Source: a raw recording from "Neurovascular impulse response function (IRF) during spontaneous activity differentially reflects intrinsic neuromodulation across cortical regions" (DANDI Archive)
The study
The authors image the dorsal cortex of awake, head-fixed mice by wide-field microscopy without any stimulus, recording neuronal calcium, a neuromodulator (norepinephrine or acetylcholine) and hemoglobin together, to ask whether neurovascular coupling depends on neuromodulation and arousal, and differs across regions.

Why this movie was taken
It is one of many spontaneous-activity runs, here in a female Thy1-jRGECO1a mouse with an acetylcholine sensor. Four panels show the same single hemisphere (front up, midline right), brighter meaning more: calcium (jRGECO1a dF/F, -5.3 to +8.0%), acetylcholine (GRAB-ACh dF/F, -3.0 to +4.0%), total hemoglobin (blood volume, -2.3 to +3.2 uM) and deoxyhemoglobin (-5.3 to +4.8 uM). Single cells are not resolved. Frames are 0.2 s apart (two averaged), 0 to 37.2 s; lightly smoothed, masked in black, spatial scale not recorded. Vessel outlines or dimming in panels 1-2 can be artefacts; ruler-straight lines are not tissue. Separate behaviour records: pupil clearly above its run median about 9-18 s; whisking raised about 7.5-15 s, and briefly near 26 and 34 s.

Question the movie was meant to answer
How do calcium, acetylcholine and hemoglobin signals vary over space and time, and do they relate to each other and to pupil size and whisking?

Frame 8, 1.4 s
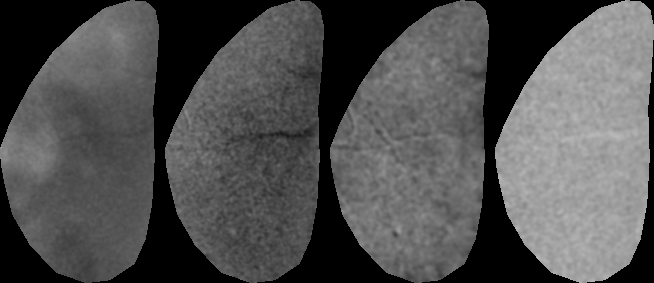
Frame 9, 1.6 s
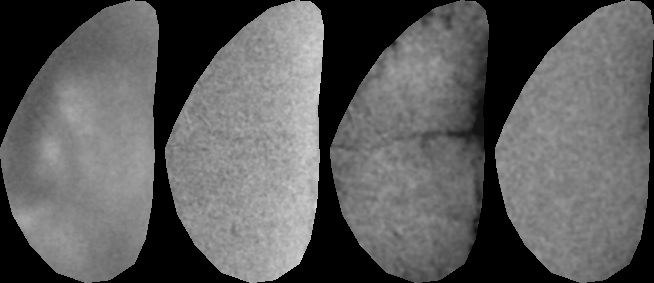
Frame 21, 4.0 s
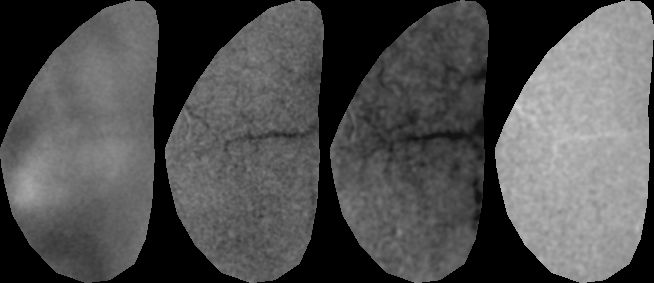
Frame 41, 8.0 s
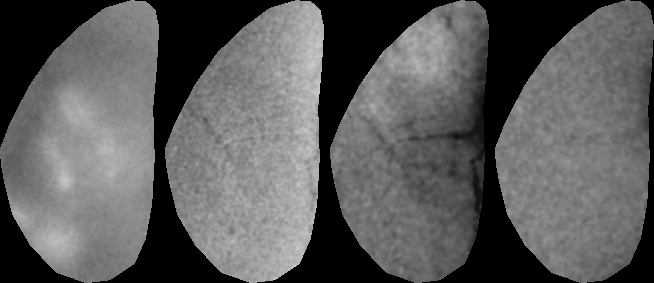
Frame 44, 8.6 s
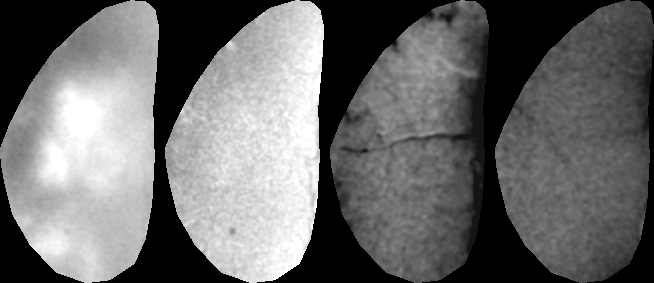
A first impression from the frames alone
A fixed anterolateral patch of cortex flips between strong firing and deep suppression at the same place. Seen: a calcium focus at nearly the same place is high at 1.0, 18.0, 24.4, 31.8 and weakly 32.4 s. It is a distinct low spot at about that place at 6.2, 7.4, 20.0, 22.6, 23.2 and 30.8 s, sometimes while neurons beside it are active. At 6.2, 7.4 and 23.2 s its lateral border with active tissue is sharp, which scattered wide-field light should blur. The notes treat the bursts and the low patches as separate shifting events and do not say that they share a site. Inference: this may be one cortical module with two preferred states, strongly driven or actively inhibited by its neighbours, rather than activity passing freely through it. The low values are relative to the run mean, so they could also be ordinary inactivity in a patch whose mean is raised by its large bursts.

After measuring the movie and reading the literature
One frontal-lateral cortical patch stands out both ways
In one resting mouse, a small fixed patch at the front-side of the cortex differs from its surroundings, in both directions, more than other cortex does, but its activity varies along a continuum, its dark moments are mostly ordinary quiet levels, and it is usually active together with, not against, its neighbour.

The interpretation fails first. Of 42 frames in which the lateral neighbour was bright, the patch was dark in only 4, against 15 expected by chance shifts. Coupling to that neighbour is positive, +0.45 after removing the global signal. No second mode was found, while a synthetic two-state control was detected. In 4 of 6 named dark frames the burst site was at the 27th to 53rd percentile of its own run. The patch mostly looks dark because tissue around it is active. The decisive tests of inhibition, cellular imaging with interneuron control, cannot be run on these data.

The observation itself is real. All 6 named bright frames peak within a few pixels of each other, and 5 of 6 named dark frames have a distinct minimum inside the same footprint; 22.6 s is part of a wider low. High and low centroids are about 2 px apart. The site has the largest local-contrast variability in the hemisphere with three background sizes, in both halves of the clip and without the arousal period. By the stricter count of strong highs and lows together it is first or narrowly second, behind a posterolateral edge site. A lateral border recurs at x54-57 in both polarities, with no large vessel along it; at 7-9 px wide it is not too sharp for scattered light.

It also looks biological. In the same mouse's other recording, midline on the opposite side, the mirror site is the maximum in 5 of 5 settings, again with bursts and dark frames. Among four other mice, one has a partly comparable spot, two do not show it clearly and one is not testable. So the claim covers one mouse. Blood volume follows the patch by about 0.8 s. The acetylcholine panel copies it at zero lag, but true covariance and sensor crosstalk are both documented for this kind of set-up.

Processing matters: dF/F against a run baseline turns quiet levels negative, and comparison with bright surroundings deepens the impression. Frame averaging and light smoothing would blur such a patch, not create it. Higher local gain probably contributes (slope 1.25).

The simplest account is a small functional field, possibly orofacial motor cortex, usually moving with its neighbours but partly independent. Tongue-jaw motor cortex is a known focal field, and orofacial cortex both falls and rises in a trained whisker task, the nearest result opened. The areal name is inference. The source paper was not found, so its figures and Methods were not checked.

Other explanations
1) Ordinary partly independent field (preferred, about 80%): as above.
2) Higher local gain (expression or optics) amplifying the shared signal: focus-on-ring slope 1.25, r2 0.77, so it likely contributes. It does not explain the site being -0.5 to -1.3% in frames 38, 101, 117 while the lateral neighbour is +3.0 to +5.6%, but such frames are few. About 12% as main cause.
3) Active inhibition or two-state module: the few opposite-polarity frames fit (4 of 42), but unimodality, ordinary levels and positive coupling oppose it. About 5%; rare, local inhibition cannot be excluded without cellular data.
4) Vessel, haemodynamic or motion artefact: no large vessel at site or border, HbT lags. About 3%.
5) Processing: dF/F against a run baseline makes quiet levels negative, and background subtraction makes a dark patch from bright surrounds. This explains much of the apparent "suppression", though not the fixed site, which survives three background sizes.

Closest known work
Nearest: PMC8285666 (passages opened): whisker stimuli in trained mice transiently reduce wide-field calcium in tongue/jaw sensory and motor cortex, later activated toward the auditory cue. Same: an orofacial sensorimotor region going both ways. Differs: trained, stimulus-locked, session-averaged, with electrophysiology; here spontaneous, unregistered, no evidence of inhibition. Left as new: only that one anterolateral spot has the largest local contrast at rest, in two recordings of one mouse.
PMC6859494 (passages opened): tongue-jaw motor cortex at 2.1-2.6 mm lateral, 1.5-1.8 mm anterior of bregma, a spot distinct from whisker motor cortex. A candidate identity; evoked mapping, no high/low switching.
PMC11177117 (passages opened): same type of imaging; high spontaneous calcium-ACh correlation, 3-9% jRGECO1a contribution to the 470 nm channel. Bears on the ACh copy, not on this patch.
PMC8385384 (passages opened): structured spontaneous wide-field flow; notes that different structures can occupy one location at different times. General kind, not this site.

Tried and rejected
Bimodality by mixture BIC, bimodality coefficient and Silverman bootstrap: none at the site; several other sites, including most in rec_16123989, favour two components by BIC, perhaps from arousal epochs (inference). Neighbour antagonism by partial and conditional correlation and circular shift: opposite result. The shift null is partly driven by the shared arousal signal, so it shows no antagonism overall rather than excluding rare inhibition. Lags: peak at 0, modest negative values (about -0.25) at 0.6-1.0 s after a 4 s high-pass; no clear alternation. Vessel alignment: none obvious. First panel comparison crashed and was redone. My first count of 2 of 4 other mice was cut to 1 of 4 after a check. Source-paper searches failed. Not possible here: Allen registration, the full run, two-photon or interneuron recording.

